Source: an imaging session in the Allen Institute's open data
# Strong gratings turn down most inhibitory cells in the visual cortex of a resting mouse

One might expect inhibitory neurons in visual cortex to work hardest when the eyes deliver the most. In this mouse they did the reverse. Of 326 inhibitory cells in the upper layers of primary visual cortex, 296 lost activity when a high-contrast grating appeared. The population's highest sustained activity came during six minutes of plain grey screen.

The way the cells recovered was just as unexpected. Fast and slow gratings both pushed them down. After a fast grating they began to climb back at once, but after a slow one they stayed down for more than a second with nothing on the screen. A small group, concentrated just under the brain surface, rebounded most after slow gratings instead. These patterns suggest that the circuit has two ways of turning its inhibitory cells down, one of which holds on after the stimulus has gone.

## The circuit and the experiment

Cortical inhibitory cells fall into a few families, and they inhibit one another as well as the excitatory pyramidal cells. Parvalbumin (PV) cells act near the pyramidal cell body. Somatostatin (SST) cells act on dendrites and also inhibit most other inhibitory families. VIP cells mainly inhibit SST cells. Layer 1, the outermost layer, has its own inhibitory cells, many marked by the gene Ndnf. Fewer active inhibitory cells therefore need not mean less inhibition of pyramidal cells.

Earlier work sets the expectation. PV and SST cells that respond to gratings are almost always excited. VIP cells and the Lamp5 family, which includes the Ndnf cells, are mixed. Only the small Sncg family is almost always suppressed (Bugeon et al., 2022, Nature). VIP cells favour faint gratings and are often suppressed by strong ones, while SST cells favour strong ones (Millman et al., 2020, eLife).

Here, a six-month-old female mouse carried the calcium indicator jGCaMP8s in inhibitory neurons of all families. No cell's family is known, so every such label below is a guess. A two-photon microscope followed the cells about 11 times a second at seven usable depths, from 36 to 280 µm, spanning layers 1 and 2/3. Cells that appeared to show up at two depths are counted once.

The mouse had no task. It watched 1,092 drifting gratings in eight directions, each lasting 2 s and followed by 1 s of grey. In one kind of block the stripes drifted at 1 cycle per second (1 Hz) and contrast varied from 5 to 80%. In the other, contrast stayed at 80% and drift varied from 1 to 15 Hz. Each block ran twice, with the long grey period in the middle. On 28 occasions a grating was skipped. The mouse fidgeted but never ran, advancing its wheel about one metre in the hour.

The logged stimulus times ran 20 s ahead of the responses and have been shifted to match. The contrast and drift rate of each trial were inferred from the order of the logged conditions and the response patterns. Activity is given in SD, the standard deviation of each cell's own smoothed calcium signal over the session.

## Grey is the active state

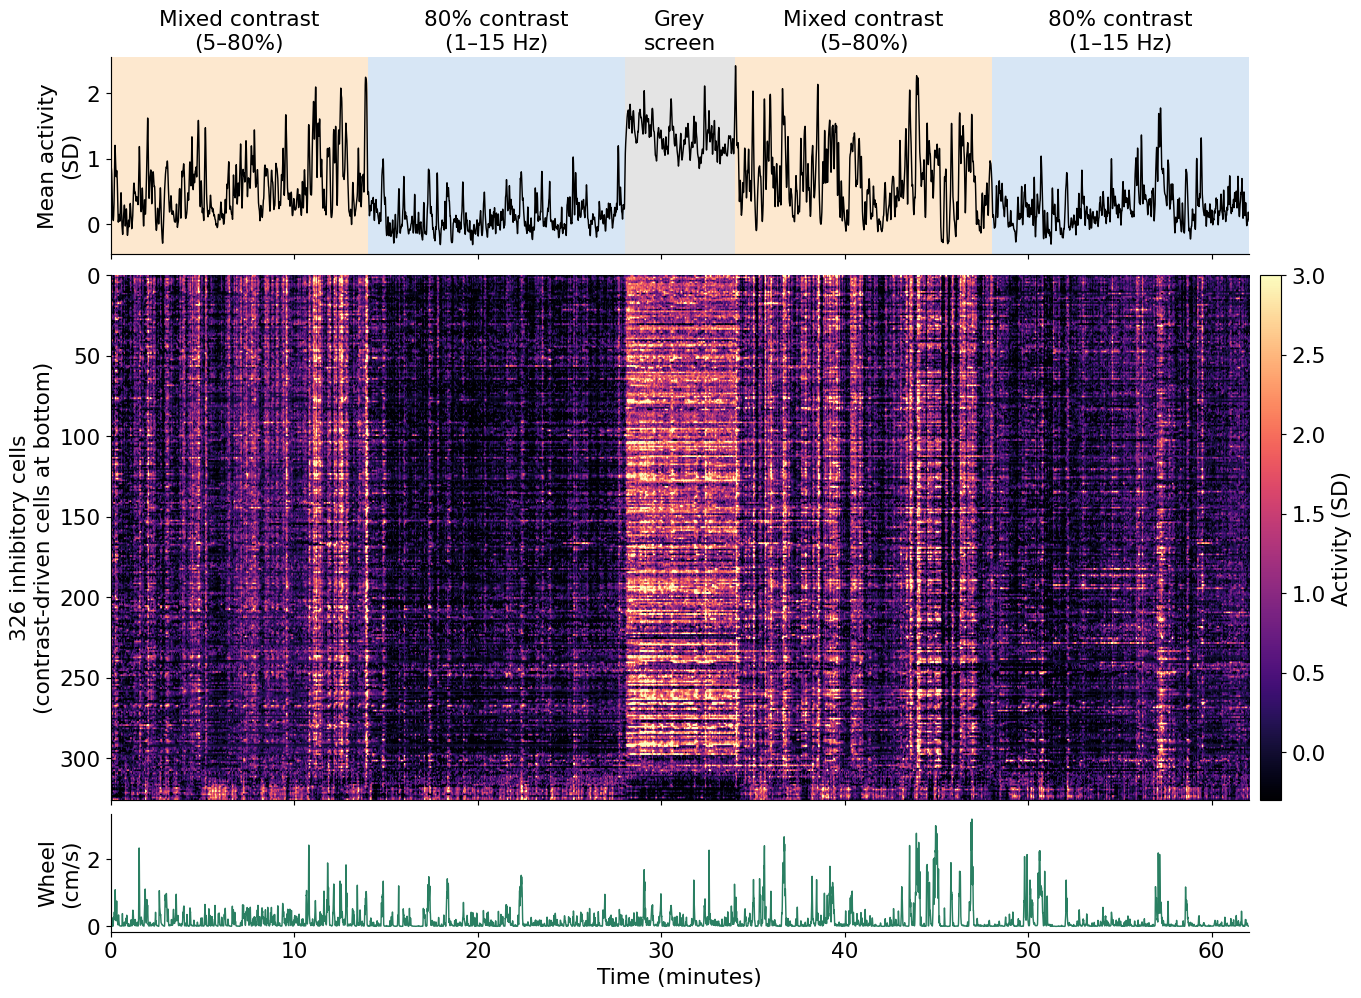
The figure shows the whole hour, with the population mean above, one row per cell in the middle and wheel movement below. The bright stripe is the grey period.

During the second half of an 80% grating, 296 cells (91%) were reliably less active than just before it, and 19 were more active. The slowest drift alone suppressed about 250 and excited about 30. Randomly placed onset times typically gave no suppressed cells and never more than 35. Suppression reached 83 to 97% of cells at every depth.

When the gratings stopped for the long grey period, ending on a fast one, the population made half of its climb in 1 s and nine-tenths in about 4 s. It then stayed high. In all, 292 cells were more active on grey than in either 80% block. The 112 brightest cells glowed a median 1.9 times as strongly in the first grey minute as in the preceding block, and still 1.7 times as strongly in the last. They were about as bright before the session's first grating. High activity thus seems to be their resting condition, which strong patterns interrupt.

Movement does not explain this, since 301 cells were suppressed on trials when the wheel was still. Glow from the surrounding mesh of fibres explains little: after it was subtracted in full, 269 remained suppressed and about 245 still preferred grey. Widening blood vessels can dim fluorescence during gratings (Yogesh et al., 2025, eLife) and may add to the slow changes. They are a poor fit to the rest: with fast gratings the signal turned within about 0.1 s of both onset and end, and cells in the same field moved in opposite directions.

The likely cause is a real fall in ongoing firing, through added inhibition or lost excitation. Its extent is the surprise, because a sample of all families should contain many excited PV and SST cells. The sample may favour cells that are bright at rest. Timing may matter too: Bugeon and colleagues used half-second gratings at 2 Hz, and in the first half-second of strong 1 to 2 Hz gratings fewer than ten cells here were yet suppressed. With longer gratings, suppression may reach beyond the families known for it.

## Suppression sets in by 20% contrast

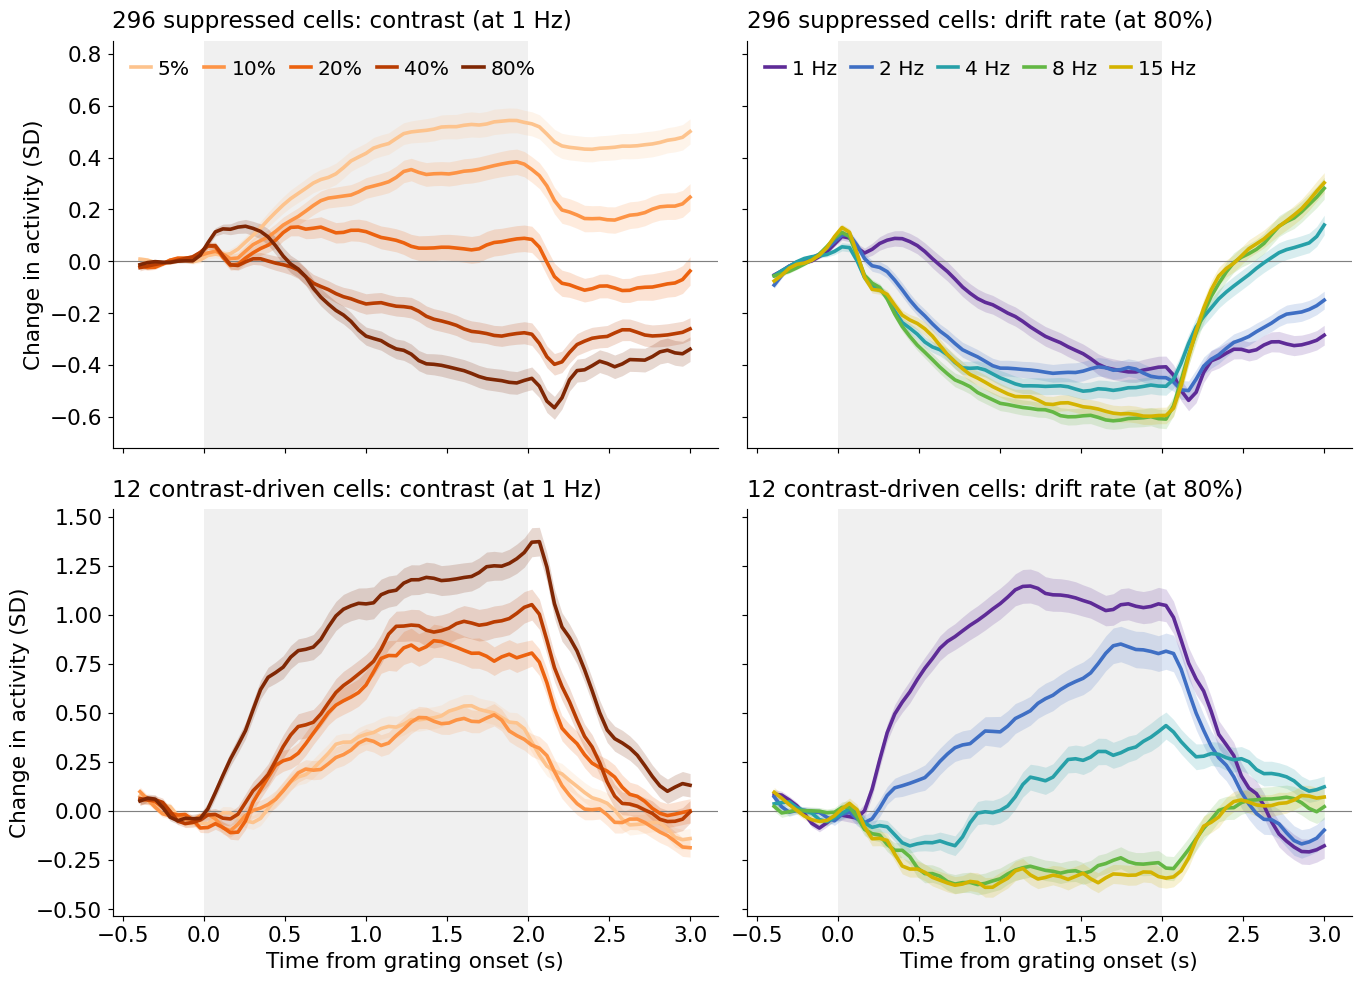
The upper panels show the suppressed majority, with the grating period shaded and bands marking the standard error across trials. At 5 and 10% contrast these cells rose, by 0.51 and 0.35 SD. At 20% they barely changed. At 40 and 80% they fell, by 0.23 and 0.40 SD. Across the whole sample, 304 cells responded more positively to the two faintest contrasts than to the two strongest.

Much of the rise at low contrast is recovery from earlier gratings. The whole population rose by 0.44 SD during faint gratings, but also by 0.34 SD on the 13 skipped trials in these blocks, and the difference was not reliable. The flat trace at 20% is therefore already a suppression, about 0.3 SD below that recovery. Even during faint gratings, the majority stayed about 0.4 SD below their level in the long grey period.

Some true excitation is likely, however. In 176 cells, activity rose with a faint grating and dropped when it ended, which recovery alone would not do. That count fell by more than half with the surrounding glow fully subtracted, so its size is uncertain.

This profile resembles that of VIP cells. In the model of Millman and colleagues, VIP and SST cells inhibit each other, VIP cells win when input is weak, and SST cells take over when it is strong. If that contest operates here, suppression has the upper hand by 20% contrast. The same profile appeared at 36 µm, where VIP cells are scarce, so it is probably not confined to one family.

## Twelve cells rise with contrast and prefer slow drift

The lower panels show the 12 cells (4%) that preferred strong gratings to faint ones. They lay between 72 and 232 µm. Their response grew from about 0.45 SD at the faintest contrasts to 1.2 SD at 80%, and 11 of them were quieter in the long grey period than in the block before it.

Eleven preferred drift at 1 or 2 Hz. The group's response was 1.08 SD at 1 Hz, 0.68 at 2 Hz and 0.24 at 4 Hz. At 8 and 15 Hz it dipped below baseline, or averaged zero with the surrounding glow subtracted. It also came later as drift quickened, reaching half its peak after about 0.45, 1.1 and 1.3 s at the three slower rates. Fast gratings of 8 to 15 Hz suppressed 311 of all 326 cells and excited just four, or about a dozen with the glow subtracted.

A strong 1 Hz grating set off an ordered sequence. The contrast-driven cells were halfway up by about 0.4 s, while the majority were still slightly above their starting level. The majority then crossed below it at 0.5 to 0.6 s and completed half their fall at 0.93 s. The delay is not just slow clearance of calcium, because the same cells fell halfway in about 0.55 s under fast gratings.

The twelve look like SST cells, and the sequence would fit their inhibiting the rest. Trial-to-trial fluctuations do not settle this. Pairs drawn from the two groups had an average correlation of 0.02, against 0.46 among the twelve and 0.34 among the majority. But movement lifts both groups and can hide an opposition. Allowing for it, the two group averages correlated at −0.16 during strong, slow gratings, and at −0.46 with the glow also subtracted, though much of that opposition was in place before the grating began.

The twelve are unlikely to be the whole cause in any case. The majority were suppressed most deeply by fast drift (0.56 to 0.59 SD, against 0.34 at 1 Hz), when most of the twelve were no longer driven. Something else must lower activity during fast drift.

## Slow gratings leave a suppression that outlasts them

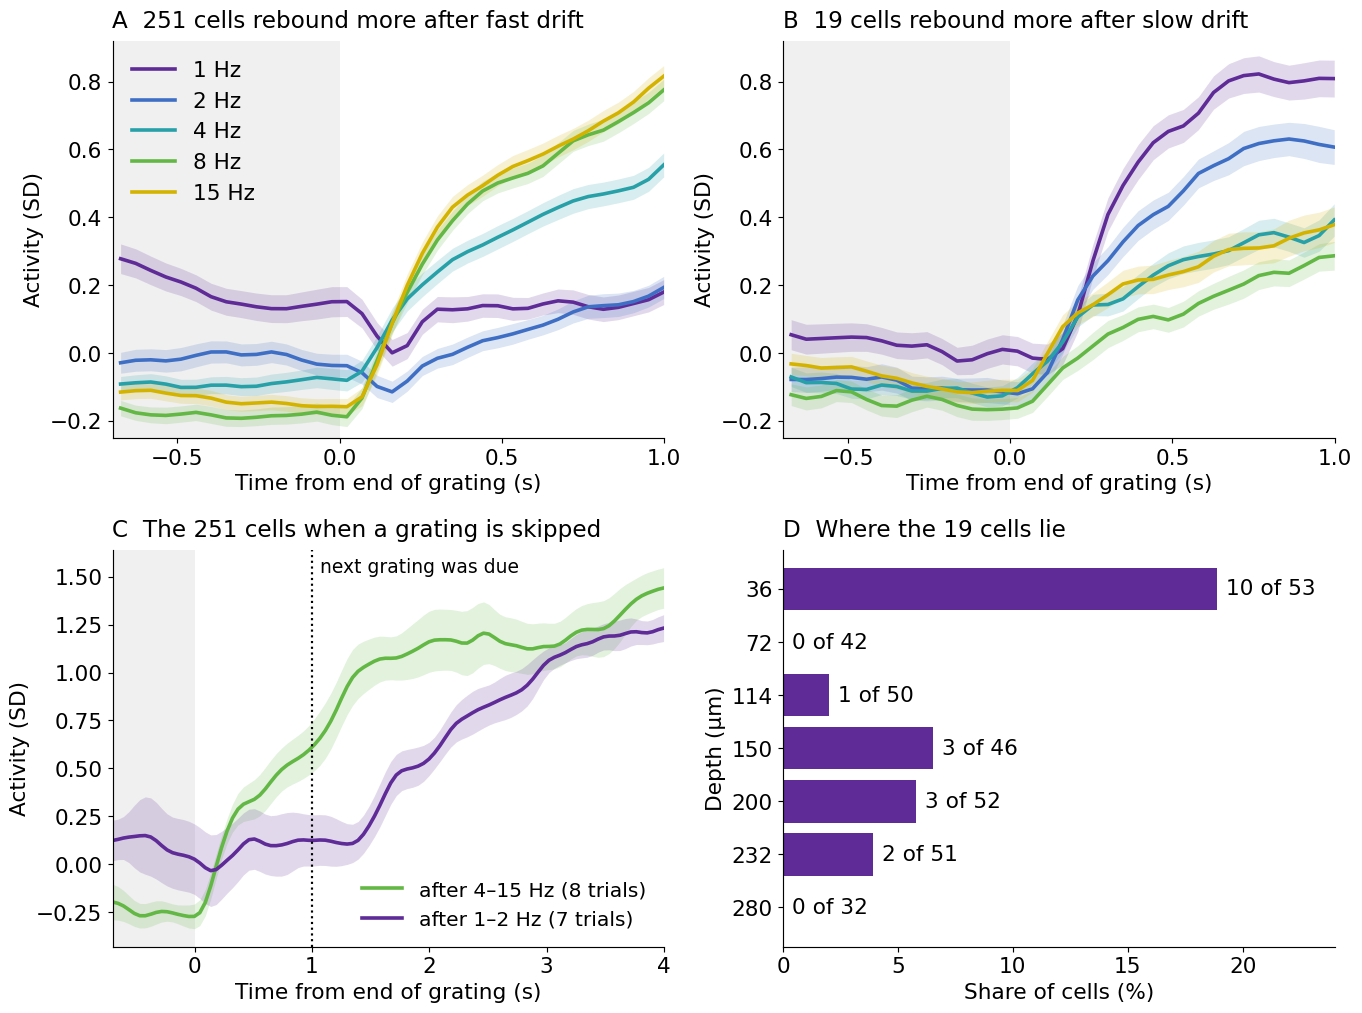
In the second after a grating ended, recovery depended steeply on how fast the stripes had moved. Averaged over all cells, the rebound was 0.01 SD after 1 Hz, 0.11 after 2 Hz, 0.45 after 4 Hz and 0.69 after both 8 and 15 Hz. The two halves of the session gave nearly the same values, as did trials without movement. In 251 cells, activity rebounded to a reliably higher level after fast than after slow drift (panel A). The surrounding fibres did the same, and subtracting their glow in full left about 150 such cells and half the rebound.

The cells were not simply springing back further from a deeper trough. On trials that ended at the same level of activity, they rebounded by 0.83 SD after fast drift and 0.14 after slow. Nor did most of them overshoot: only 48 of the 251 exceeded their grey-screen level. After a 1 Hz grating, activity even dipped further for a moment, about 0.15 s after the stripes vanished.

The skipped gratings reveal how long the hold lasts, because they left 4 s of grey (panel C). After drift at 4 to 15 Hz, the cells were halfway recovered in a median of 0.8 s. After 1 or 2 Hz, they barely rose for about 1.4 s and took 2.1 s to get halfway. Both cases ended at a similar level. There were only eight and seven such trials, the slow ones all in the last block, but their recovery times did not overlap (0.4 to 1.2 s against 1.6 to 2.6 s).

A plausible guess is that fast drift withdraws excitation, which returns as soon as the stripes go. Slow drift would additionally recruit a long-lasting inhibition, perhaps through slow GABA-B receptors, or leave the excitatory inputs adapted. The contrast-driven cells prefer just the drift rates that leave this trace. Yet their response on a given trial predicted a smaller rebound only weakly (correlation −0.10 over 436 trials).

Expectation is another candidate for the late climb, which began shortly after the next grating was due. VIP cells are known to ramp up when an expected image is omitted (Garrett et al., 2020, eLife). With a fixed gap between gratings, this session cannot separate an expectation from an inhibition wearing off.

## A group concentrated near the surface rebounds after slow drift

Nineteen of the suppressed cells broke the rule (panel B). They fell during strong gratings, like their neighbours. But they rebounded by 0.75 SD after 1 Hz drift and only 0.35 to 0.40 SD after 8 and 15 Hz. They reached half their rebound 0.3 s after a slow grating ended, while the majority were still held down.

The behaviour held up in the contrast blocks, whose rebounds played no part in picking these cells. There, their rebound grew from nothing at 5% contrast to 0.79 SD at 80%, while the other suppressed cells rebounded by only 0.02 SD at 80%.

Ten of them lay in the top plane, at 36 µm. They made up 19% of the cells there, against 3% of those deeper (panel D; p = 0.0002). The bias remained among bright cells alone, at 9 of 40 against 3 of 72. It did not extend through layer 1, since none of the 19 lay at 72 µm. Even in the top plane, 35 of the 53 cells followed the majority rule.

In auditory cortex, strong sounds suppress layer 1 Ndnf cells, and blocking SST output turns that suppression into excitation (Abs et al., 2018, Neuron). A similar link could operate here. The 19 cells rebound most after the very stimuli that drive the twelve SST-like cells, and they rise as those cells fall. They may be released from a fast inhibition while escaping the slow one that holds their neighbours. If so, the end of a slow, strong pattern briefly shifts inhibition toward a few cells, half of them placed among the uppermost pyramidal dendrites.

## Preferences are stable, and suppressed cells still carry direction

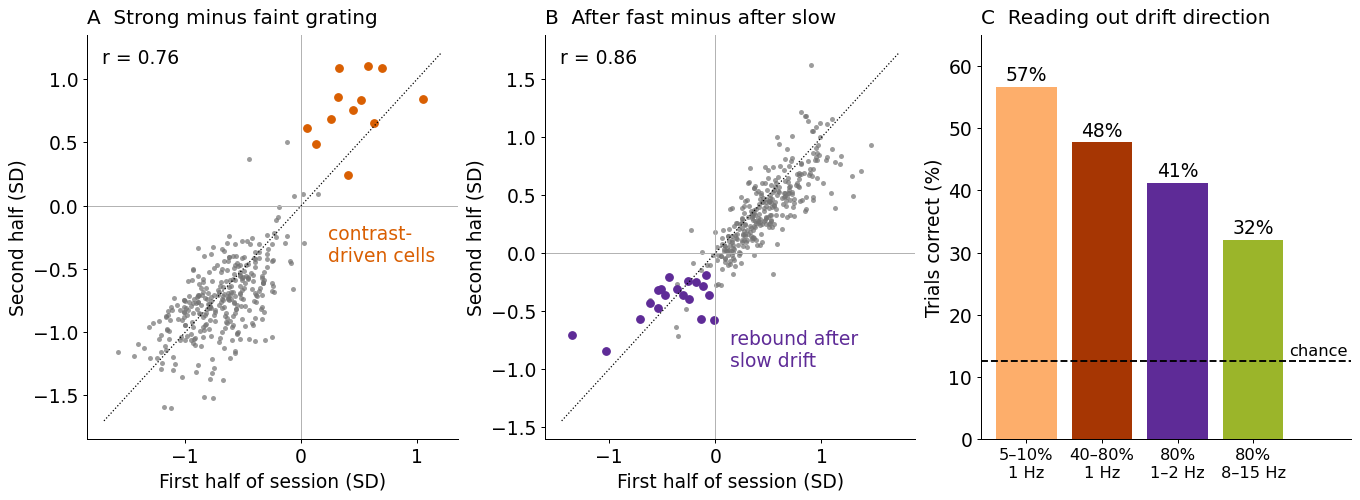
Cells kept their roles between blocks that began 34 minutes apart. The difference between a cell's responses to strong and faint gratings kept its sign in 322 of 326 cells and correlated at 0.76 across halves (panel A), or 0.54 among the suppressed cells alone. The difference between its activity after fast and after slow drift correlated at 0.86 (panel B). All 14 cells picked as rebounding after slow drift from the first half alone kept that preference in the second. Panel B also shows a continuous spread, so these cells may be one end of a range and not a separate type.

The cells were not indifferent to what the grating showed. At 5 to 20% contrast, 208 responded differently to different drift directions, beyond what the population did in common. The tuning was modest, accounting for a median 9% of their remaining trial-to-trial variation. Of 130 cells tuned in the first half, 65 kept exactly the same best direction and 90 kept the same axis of motion.

Patterns learned from one half of the session identified the direction of a faint grating in the other half on 57% of trials, where chance is 12.5% (panel C). Strong 1 Hz gratings gave 48% and fast ones 32%. The suppressed cells alone gave 46% for faint gratings and 44% for strong ones. Stripes of only 5 to 10% contrast were therefore represented at least as well as bold ones. A likely guess is that each cell receives mildly direction-biased excitation from nearby pyramidal cells, on top of a suppression that is largely shared.

## Fidgets lift both camps together

Although the mouse never ran, its movements mattered. Around 37 large, isolated fidgets, 270 cells became more active and one became less so. The average rise was 0.53 SD, and 0.59 SD in the contrast-driven cells. Most fidgets were much smaller. Across about 250 of all sizes, the population rose by only 0.13 SD, while the contrast-driven cells rose by 0.37 SD, nearly three times as much. With the average effect of the stimuli set aside, population activity correlated with wheel movement at 0.50, whereas time-shifted comparisons mostly stayed within 0.08 of zero.

Contrast thus pushes the two camps apart, while movement raises both. Fast gratings still lowered activity on the 15 trials when the mouse moved during them. Locomotion is known to raise the activity of VIP, SST and PV cells alike during visual stimulation (Pakan et al., 2016, eLife), and an arousal signal such as acetylcholine may do the same during a mere shuffle of the feet. Without pupil measurements, that remains a guess.

## What this session leaves open

This is one patch of cortex in one mouse that sat almost still, and a running animal might give quite different proportions. Calcium signals may under-report fast-firing PV cells, and movements of the eyes and brain were not measured. The patch's position in the visual field was not mapped here, and a stimulus falling mainly around its receptive fields would exaggerate suppression. Pyramidal cells were not recorded, so it is unknown whether they were released from inhibition or were falling silent too.

The two-process account does make a prediction. If SST cells supply the lasting suppression, silencing them should shorten the pause after slow gratings and weaken the rebound near the surface, while leaving much of the suppression by fast gratings in place.

